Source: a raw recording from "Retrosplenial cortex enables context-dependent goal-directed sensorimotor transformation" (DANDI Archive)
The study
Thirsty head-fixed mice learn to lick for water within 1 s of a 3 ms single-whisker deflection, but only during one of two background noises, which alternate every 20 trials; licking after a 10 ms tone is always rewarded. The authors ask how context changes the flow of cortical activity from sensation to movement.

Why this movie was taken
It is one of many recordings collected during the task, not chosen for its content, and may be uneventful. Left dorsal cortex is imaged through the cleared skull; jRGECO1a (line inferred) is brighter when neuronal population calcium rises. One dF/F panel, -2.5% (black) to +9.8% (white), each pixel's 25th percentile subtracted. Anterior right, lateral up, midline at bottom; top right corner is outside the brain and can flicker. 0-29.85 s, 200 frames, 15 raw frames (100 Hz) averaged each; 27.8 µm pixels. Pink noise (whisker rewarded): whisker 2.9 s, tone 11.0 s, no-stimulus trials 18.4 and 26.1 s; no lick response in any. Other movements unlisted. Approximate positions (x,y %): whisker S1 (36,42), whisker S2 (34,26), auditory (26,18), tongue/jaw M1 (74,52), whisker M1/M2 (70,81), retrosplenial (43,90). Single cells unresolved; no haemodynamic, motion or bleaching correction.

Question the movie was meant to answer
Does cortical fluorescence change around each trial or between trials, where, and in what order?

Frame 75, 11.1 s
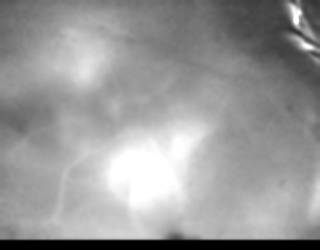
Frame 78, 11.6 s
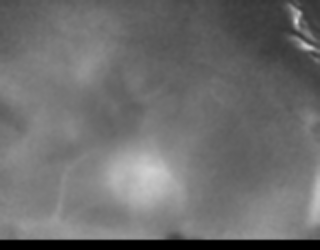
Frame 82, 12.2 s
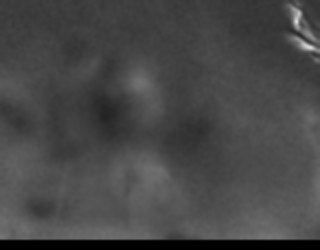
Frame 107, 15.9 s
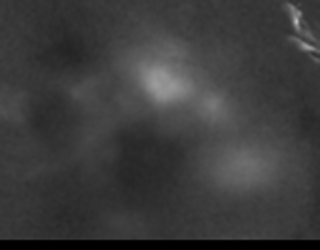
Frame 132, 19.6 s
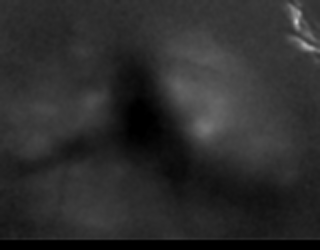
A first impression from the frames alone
The frontal patch seems to move with the S1 focus, as two linked maps would. The frames show S1 foci paired with a separate frontal patch at 14.4, 15.9, 16.2 and 18.8 s, with quieter cortex between them in most cases. At 14.4-15.9 s the S1 focus is anterior, on the mouth side, and the frontal patch lies nearer tongue/jaw M1. At 18.8 s the S1 focus has moved back to the whisker border and the frontal patch lies more medially, nearer whisker M1/M2. At 16.2 s both are elongated. From other work, S1 and motor cortex are joined by topographic projections. Spontaneous events may therefore trace matched points in the two maps without any stimulus. Only a few events support this, and positions are read by eye.

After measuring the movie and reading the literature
Sensory hot spots have matching frontal hot spots
In one mouse, and more weakly in a second, the spot of frontal cortex that brightens together with a patch of face-sensing cortex depends on where that patch is, as expected from wiring already known to join the two areas, although the count of separate events is small.

The limits come first. The clip holds few separate events. Reduced to one S1 peak per cluster there are 10, and S1 position then predicts frontal position only marginally (rho -0.54, p 0.057). A smaller p from 24 clustered peaks is not used; a time-shift test of those peaks gives 0.011. No other calcium movie is significant at the event level: PB177 reaches p 0.075 with 14 events, and the remaining two offer 3 and 2 pairs. Causal wiring, direction and spontaneity could not be tested.

What can be seen is this. At 3 of the 4 times named by the first reader the pair is placed as described: an anterior S1 focus with a lateral frontal patch at 14.4 s, an intermediate pair at 15.75-15.9 s, and at 18.75 s a focus at the whisker border with a medial patch, the cortex between being almost dark (7.1, 0.3 and 1.8% dF/F). The fourth, 16.2 s, is elongated and ambiguous.

Seed maps give the stronger case. The separate frontal satellite slides medially as the S1 seed moves posteriorly (129 of 140 seeds, R2 0.95, both halves). Of the three other calcium movies, PB177 repeats this with nearly the same slope, PB175's other movie does so weakly and PB176 does not.

Could processing make it? The 150 ms averaging hides order, and the baseline subtraction adds only a fixed offset per pixel. Filtering and global-signal removal matter more: without the latter only 63 of 108 seeds keep a satellite, at a looser criterion. Yet six synthetic movies with unlinked sources produced 0-10 satellites of 108, against 95 here, and the islands are visible in raw frames. tdTomato movies lack focal events, though one passes a correlation test, so correlation alone proves little. The clip itself is a 30 s excerpt.

The likeliest reading is the known mirrored map from somatosensory to motor cortex, shown by tracing and stimulation in PMC11469677, with spontaneous barrel-motor coupling in PMC5328594 and area-level seed maps in the source (PMC13313688). Whether the partner moves continuously or jumps among two modules is undecided: a line predicts better in the main movie, two modules in PB177. Face movements, unlisted here, could drive both maps together.

What is left as modestly new is the same mapping seen in ongoing activity along the orofacial-to-whisker axis, in 2 of 3 calcium mice by seed map. Face video, 100 Hz frames and the many events of a whole session would settle it.

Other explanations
1. Unlisted whisker, jaw or lip movements activate matched sensory and motor spots in parallel. For: zero lag at 150 ms, awake mice, movements unlisted. Against: nothing here excludes it; it also needs two aligned maps. About 45% as the trigger of many events; it can hold together with the best explanation.
2. Two or three fixed S1-frontal modules, not a continuous map. For: in PB177 a two-module model predicts held-out events better than a line (2.5 against 3.2), though hardly better than a constant (2.6). Against: in the main movie a line does better (6.7 against 7.8, constant 8.1; n=10); smooth sliding of the satellite, which blur could also smooth. Undecided, about 35%.
3. Analysis or blur: filtering, global-signal removal, spatial spread. For: far fewer satellites without global-signal removal; anterior S1 seeds merge with frontal cortex; a tdTomato movie passes one correlation test. Against: 6 synthetic movies with unlinked S1 and frontal sources gave 0-10 of 108 satellites, against 95 here; islands are visible in unfiltered frames. About 8%.
4. Chance or few events. For: independent-event p 0.057. Against: time-shift p 0.011, split halves, second mouse's seed map. About 8%.

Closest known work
PMC11469677 (eLife 2024; passages opened) is nearest. Axon tracing and optogenetic stimulation with jRGECO1a widefield imaging in awake mice show a mirror-reflected map of somatosensory cortex in motor cortex at about half size; more lateral sensory sites pair with more anterior motor sites. It cites Ferezou 2007, Matyas 2010 and Mao 2011 for whisker somatotopy in frontal cortex (not opened by me). Same: two linked, mirrored, compressed maps. Differs: evoked, posterior barrel field and SSs, mediolateral axis. Left as new: ongoing activity and mainly the antero-posterior S1 axis, in 2 mice at seed level.
PMC5328594 (eLife 2017; passages opened): spontaneous GCaMP seed-pixel maps link barrel and motor cortex and reflect axonal projections, citing Mohajerani 2013 and Vanni and Murphy 2014 (not opened). Differs: no position-to-position regression in what I read.
PMC3556600 (passages opened): rat SI barrel projections end in a strip of MI; tracing with microstimulation.
PMC13313688 (passages opened): the source; area-level seed maps.

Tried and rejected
Frame-by-frame peak pairing: main rho -0.64 (8 groups -0.83), but other calcium movies +0.21, +0.07, +0.23; contaminated by window edges and by the large medial activation at 8-12 s. The permutation p 0.0002 on 24 peaks is withdrawn as evidence, since peaks cluster in time; likewise p 0.003 for the 2D fit. Whisker-evoked frames as a reference: inconsistent weak peaks, one or two trials per movie. Map transfer: PB177's map keeps rank order of PB175 peaks (rho 0.64) but errs more than a constant (5.7 against 4.4%); PB175's map on PB177 peaks likewise (3.8 against 1.6%), and PB177's own map barely loses to a constant on its own peaks (1.8 against 1.6%). The scored shift test gave NaN nulls for tdTomato and is not used there. Fixed-spot correlation is not specific: PB195 tdTomato passes. Shift-null rho alone reaches about +/-0.8 with few seeds.

